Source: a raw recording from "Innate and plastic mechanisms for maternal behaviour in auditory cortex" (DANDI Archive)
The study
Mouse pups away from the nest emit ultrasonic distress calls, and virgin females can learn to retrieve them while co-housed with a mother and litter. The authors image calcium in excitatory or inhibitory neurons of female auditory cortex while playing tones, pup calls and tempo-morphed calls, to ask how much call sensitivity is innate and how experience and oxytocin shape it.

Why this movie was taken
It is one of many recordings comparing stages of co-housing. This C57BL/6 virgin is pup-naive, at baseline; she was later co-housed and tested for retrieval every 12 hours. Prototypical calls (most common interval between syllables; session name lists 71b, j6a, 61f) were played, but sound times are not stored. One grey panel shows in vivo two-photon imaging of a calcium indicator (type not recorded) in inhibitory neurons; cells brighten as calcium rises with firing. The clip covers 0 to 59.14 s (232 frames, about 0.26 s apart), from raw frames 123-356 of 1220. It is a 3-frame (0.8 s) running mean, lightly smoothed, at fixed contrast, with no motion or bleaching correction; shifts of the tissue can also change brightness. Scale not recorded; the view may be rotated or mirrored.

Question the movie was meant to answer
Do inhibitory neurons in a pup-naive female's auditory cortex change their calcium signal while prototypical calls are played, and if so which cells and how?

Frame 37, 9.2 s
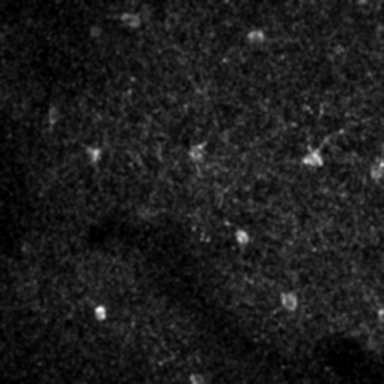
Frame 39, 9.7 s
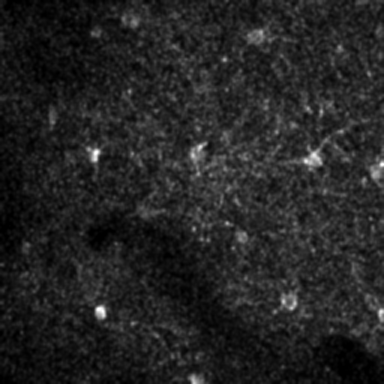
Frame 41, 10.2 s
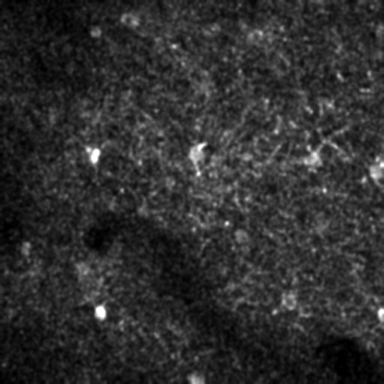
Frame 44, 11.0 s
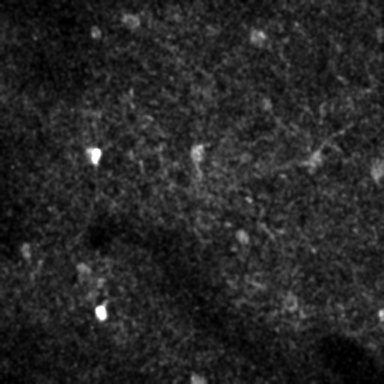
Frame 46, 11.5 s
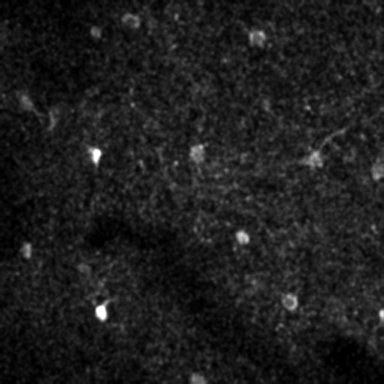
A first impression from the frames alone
The movement-linked small interneuron may fire rhythmically, about every 2.7 s. Rises noted separately line up when listed together: about 3, 5.9, 8.7, 11.5 and 13.8 s, then 30.2, 32.3, 34.8, 37.5, 40.5, 43.3 and 46.1 s. Most intervals are 2-3 s. Each run averages near 2.7 s and stops when the tissue becomes still. The soma stays compact and in place while the ring-shaped soma near the round gap does not follow. The cell could follow a slow rhythm of arousal, whisking or body movement, or generate rebound bursts. The rhythm is also near half of the suspected 5.1 s sound schedule. Two rivals are breathing or heartbeat aliased by the roughly 3.9 Hz frame rate into slow focus changes, and my reading the times by eye after the fact.

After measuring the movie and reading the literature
Interneuron flashes follow tissue shifts; no proven rhythm
One small inhibitory neuron in one mouse's auditory cortex brightened 15 times in a minute, each time with or just after a small shift of the tissue, so it more likely follows brief movements than keeps its own 2.7-second beat.

First, the limits. A rhythm needs the full 1,220 frames, and a calcium origin needs a second colour or depth record; neither is available. Everything below concerns one soma in one mouse.

The flashes are real and close to the first reader's times, with three clear ones (22.79, 25.35, 57.09 s) left out. The cell keeps its outline. In some stretches intervals look regular: 2.30-2.82 s, then 1.79-3.07 s.

A rhythm is not shown. The autocorrelation has one side peak at 2.56 s and none at the second multiple. Several surrogate tests are nominally significant and others are not; the one fitted to the trace gives P 0.083. Cell and period were picked by eye. The running mean may help chance intervals look even, and a 59 s excerpt may catch a lucky run.

Movement is the stronger association. All 15 clear flashes fall 0-1.02 s after a tissue-movement event (5.8 expected). This stays 15 of 15 with the soma masked from registration, and falls to 10 of 15 only with strict thresholds plus clipping. Within restless runs alone it is 14 of 14 against about 7, P 0.002 or less, so it is more than a restless-versus-still difference. Twelve lags are positive, three zero, none negative. No other cell of 11 comes near, although the ring soma has a weak excess (14 of 25) that qualifies the claim that it does not follow. When tissue is still the cell is quiet.

Against a full movement account: 3 of 18 movements have no matching peak, and a regression leaves over half the band power and a weak side peak. The movements are not demonstrably periodic either.

Focus change is the main rival. Flash size is unrelated to displacement and several cells fall while this one rises. But another cell's brightness is explained by instantaneous shift even better than this one's, and most lags are near the averaging blur. I leave 20% for focus. Rows move in phase, disfavouring but not excluding aliased breathing.

Five days later, what looks like the same cell follows movement in 10 of 12 peaks (4.5 expected, P 0.009) without a clear rhythm.

I infer a movement- or arousal-linked interneuron, about 75% likely; twitching, arousal, cause and subtype are untested. Such cells are known: PMC6751373 states that auditory-cortex VIP cells are activated by movement, and PMC13326863 ties brief whisker twitches to auditory-cortex cells. The source paper could not be read. The intrinsic-rhythm and rebound readings are not supported.

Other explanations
1. Focus change during movement (about 20%). A direct depth or second-colour test cannot be run. For: instantaneous shift explains 33% of this trace, and 45% of another cell's ('top'), so shift-linked brightness exists in the field; image sharpness and shift share the 0.3-0.45 Hz band. Three of 15 peaks have zero lag, and the typical lag (1-3 frames) is near the 3-frame blur. Against: no relation of peak size to displacement (Spearman 0.03, n 18, soma masked), though in-plane shift need not measure depth; outline unchanged; about threefold rise at the largest peaks, while 5 of 11 other cells fall at P under 0.05 and none rises significantly. Some of that fall accompanies an 8% drop in neuropil.
2. Aliased breathing or heartbeat (under 10%). Rows move in phase: well-measured strips within about 20 degrees, one weak strip 31 degrees. Decimated fast frames would hide the phase step, so this is not excluded.
3. Intrinsic rhythm or rebound bursts (about 5%). Against: peaks follow movements and vanish in stillness; no second autocorrelation multiple; no rhythm on day 5. For: the residual side peak.
4. Sound pacing at half the schedule (under 5%). Neuropil pulses at about 0.3, 10.3, 31, 41.2 s; no locking of the peaks. Sound times are not stored, so sound-triggered movement on some trials is untested.
5. Chance regularity of smooth transients is not rejected for the rhythm itself and fits the favoured view.

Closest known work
Nearest opened: PMC13326863 (passages): brief spontaneous whisking bouts come with whole-body twitches and pupil dilation, and 399 of 6,359 (6.3%) auditory-cortex excitatory neurons are modulated by them. Same: brief movement-linked activity in auditory cortex during sound sessions. Differs: excitatory cells, direct video; passages read give no 2.7 s rhythm.
PMC6751373 (passages): states that auditory-cortex VIP interneurons are activated during movement, citing Fu et al. 2014 (not opened). Same: movement-activated inhibitory cells, same area. Differs: locomotion, identified type.
PMC9279161 (passages): V1 inhibitory subtypes differ in state modulation. Differs: area, identified types.
PMC11424404 (passages; V1 facial motion and VIP cells) and PMC8058405 (abstract passages; VIP circuits do not mediate running effects in auditory cortex) are more distant.
Left as new: only that one unidentified cell follows small tissue shifts nearly one for one; no new principle.

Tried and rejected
Cannot be run: spectrum of the full recording; depth or second-colour control; behaviour video; sound alignment.
Could processing cause it? Projection: none, one plane. Averaging: the 3-frame (0.8 s) running mean smooths peaks and blurs lags by about one frame, and can make chance intervals look more regular; surrogates in a check (AR(1)) and a check included it. It cannot make one soma brighten alone. Excerpting: 59 s of a longer recording, so an apparently regular run may be chance. Fixed contrast clips the top of some peaks.
Tests: 2.56 and 5.12 s locking absent, 10.24 s weak (R 0.24). Movements themselves against surrogates: x P 0.435, y P 0.145 in the main clip; day-5 x P 0.005, one of 12 shift traces, so the movements are not proven periodic here. Masked and clipped registration, within-run shifts and 11 other cells did not overturn the movement link. Vessel brightness against the cell: r -0.21 and -0.10. Sharpness against the cell: r 0.15. A search for a published rhythm near 0.3 Hz found none, which is weak evidence.

